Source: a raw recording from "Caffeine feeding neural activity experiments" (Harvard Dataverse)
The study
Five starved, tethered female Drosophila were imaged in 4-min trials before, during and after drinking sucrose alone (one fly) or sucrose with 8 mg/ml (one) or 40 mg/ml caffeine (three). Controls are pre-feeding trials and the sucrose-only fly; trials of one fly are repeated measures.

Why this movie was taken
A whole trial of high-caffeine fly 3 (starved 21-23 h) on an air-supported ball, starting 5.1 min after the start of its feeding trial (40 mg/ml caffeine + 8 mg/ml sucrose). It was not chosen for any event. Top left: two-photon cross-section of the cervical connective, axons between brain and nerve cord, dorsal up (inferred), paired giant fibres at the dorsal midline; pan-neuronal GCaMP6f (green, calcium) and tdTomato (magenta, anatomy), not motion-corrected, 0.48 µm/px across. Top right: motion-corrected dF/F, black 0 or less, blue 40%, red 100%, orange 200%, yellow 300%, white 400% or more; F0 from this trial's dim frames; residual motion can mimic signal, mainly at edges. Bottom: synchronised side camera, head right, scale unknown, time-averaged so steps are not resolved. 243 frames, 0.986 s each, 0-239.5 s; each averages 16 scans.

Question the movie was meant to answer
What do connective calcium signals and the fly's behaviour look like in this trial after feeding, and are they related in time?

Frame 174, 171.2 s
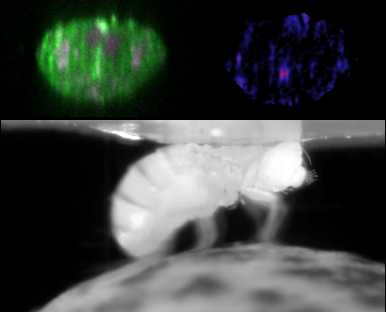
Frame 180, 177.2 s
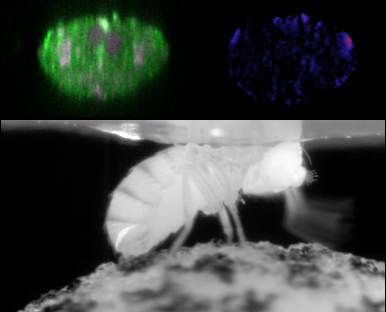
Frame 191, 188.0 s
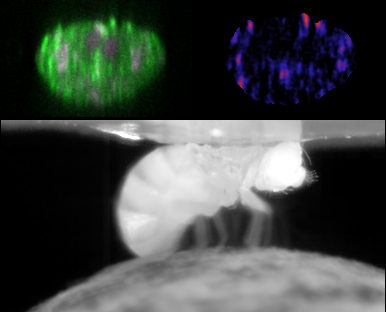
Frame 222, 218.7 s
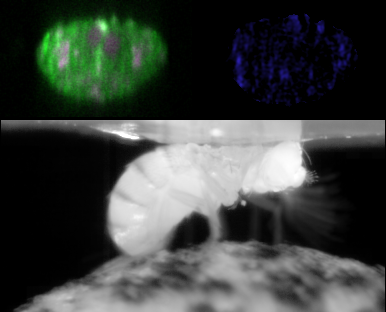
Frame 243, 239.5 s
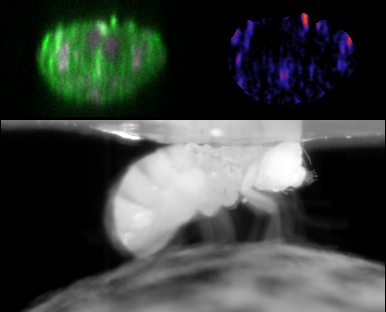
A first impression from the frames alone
Ventral midline pair silent while front and middle legs and ball still move: it may need hindleg stepping. Seen: at 197.9 s the fore and middle legs blur under the body over a fast ball while the hindlegs streak behind the abdomen. The midline pair is near 2%, against about 45% in the walk before (189-191 s), and the section stays sharp. Similar drops with a moving ball occur at 65-67 s, 94-95 s and 160-166 s, and the pair returns when whole-body stepping resumes (68-69 s, 148.5 s). So ball motion and general leg effort do not recruit it. Inference: the pair may depend on hindlegs joining the step cycle (for example, ascending report from the hindleg segment) or on a forward-walking command withheld in this mode. Backward pushing is an alternative, as averaged frames do not show ball direction.

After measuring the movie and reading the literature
Midline nerve-fibre pair falls silent while fly moves
In one tethered fly, a small pair of nerve-fibre spots between brain and nerve cord lights up in ordinary walking but goes dark in bouts where the ball still turns while the hind legs trail behind, so the spots seem to follow how this fly walks and not movement as such.

The cervical connective carries traffic between the fly's brain and nerve cord. The first reader saw a ventral midline pair of spots go dark in bouts when the ball still moves and the hind legs trail, and proposed that it needs hind-leg stepping.

The observation holds in this movie. The pair is at 62-66% in ordinary walking (frames 192-194) and 0-7% in frames 199-202, with blurred ball, fore and middle legs. In 165 ball-moving frames it falls as the hind-leg streak strengthens (rho -0.74): 21 of 36 strong-streak frames are below 10%, against 0 of 58 weak-streak frames, and 7 of 7 off bouts have above-median streaks. Frames 167-168 are off with weak streaks. The tdTomato signal at the same pixels is flat (1.44 on, 1.44 off) while GCaMP falls from 1.60 to 1.22, so colour scaling or simple movement does not explain it, although the section does shift between modes and the relation drops to -0.54 once shifts and ball texture are removed. Two corrections: frames 197-198 were still on, and the 65-67 s drop is partial.

It repeats in the same fly before feeding (rho -0.68; 6 of 6 bouts), so caffeine is not needed, but tdTomato changed there too (1.17 to 1.02, against 1.63 to 1.08 in green). Three other flies do not show it convincingly; in the sucrose fly the raw ratio is unrelated (rho -0.01). One movie cannot test it. The claim therefore concerns one animal.

A strict need for hind-leg stepping is not shown. Six of 36 strong-streak frames have an active pair, and the low-caffeine fly's spot is bright with streaking hind legs. One-second averaging can mix states and cannot tell idle hind legs from hind legs stepping behind the body. Lateral spots follow the same rule, so the effect is not private to the pair.

Ball direction is partly recoverable. With three depths required to agree, 0 of 242 unrelated pairs pass; 8 of 8 on and 11 of 12 off pairs turn in the forward-walking direction, and 6 of 6 and 6 of 6 before feeding. This weighs against backward walking, but only slow rotation is measurable, no pair within frames 199-202 passes, and turning is untested.

My reading is gating by walking mode, about 60%. Cause, cell identity and direction of traffic are untested. The source paper mentions walking-associated fluctuations and late caffeine waves in the passages read. The nearest paper, Chen et al. 2023, already reports ascending neurons coding states such as forward walking and pushing and not leg pairs; what is left as new is this pair's near-rest level in a moving, hind-leg-trailing mode, not found in print in five searches.

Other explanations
1. Hind-leg stepping or ascending T3 report drives the pair (first reader): for, H is the best single predictor (log H alone R2 0.48). Against: 6 of 36 strong-streak frames have P > 30 (7, 29, 112, 123, 145, 212), also 197-198; low-caffeine fly spot 55-99% with streaking hind legs (frames 27, 28, 131), though that spot's homology is unknown. One-second bins may mix an on half and an off half, so intermediate exceptions are weak. About 17%.
2. Backward walking, forward-walk signal withheld: for, long rearward reach and the hind-leg role in moonwalking. Against: 11 of 12 main and 6 of 6 pre-feeding measurable off pairs turn the forward way, but fast rotation is unmeasured. About 9%.
3. Turning or speed code: rho with ball texture only -0.14 among moving frames; turning untested. About 7%.
4. Movement of the section: image position differs between on and off (about 4 px vertical, 3 px lateral) and the H-P relation drops to -0.54 after shifts; against, tdTomato flat and position-matched ratios hold; but tdTomato is not flat in the pre-feeding movie. About 5%.
5. Proboscis or foreleg posture: proboscis looks extended in several off frames of other movies, not noticed in frames 199-202; foreleg index partial 0.36 here, but rho -0.25 before feeding. About 2%.
6. Caffeine: not needed.

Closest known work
PMC10076225 (Chen 2023; opened, passages), nearest: sparse ascending neurons encode forward walking, resting, pushing; treadmill pushing is its own class, and activity largely could not be explained by leg pairs or joint angles. Same: state and not limb coding. New here: a pair position in pan-neuronal data that is walk-active yet near rest level in a hind-leg-trailing, ball-moving mode.
PMC9605690 (Aymanns 2022; opened): descending axons; walking mostly dorsal, a ventral medial pair encodes head grooming, backward walking not analysed. Differs: our pair is walk-active.
PMC6197219 (Chen 2018; opened): dMANs when all six legs push, MDNs in backward walking, DNa01 in forward walking and turning.
PMC7710706 (Feng 2020; opened): hind legs dominate MDN backward walking; nothing on this pair in the passages read.
PMC9411199 (source; opened).
PMC11446846 and PMC12778575 (not opened): search hits on halting and steering.

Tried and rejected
- First hind-leg window (y 235-262) missed part of the streaks; replaced by a dark-background mask.
- Foreleg bend as a better predictor: weaker (partial 0.36) and not general.
- Ball texture as speed cause: rejected within moving frames.
- First ball-direction test (all 12 on and 12 off pairs rearward) was too generous: some pairs had implausible shifts (-28.5, -22.25) or disagreed over depth, and before feeding 2 of 10 on pairs were opposite. Replaced by the strict test of a check.
- A check failed on syntax; rerun as a check.
- Outside ball-moving frames, high H can be a resting leg or a stray object (pre-feeding frames 42-43).
- The pair's pixels were chosen from four bright frames, not from H.

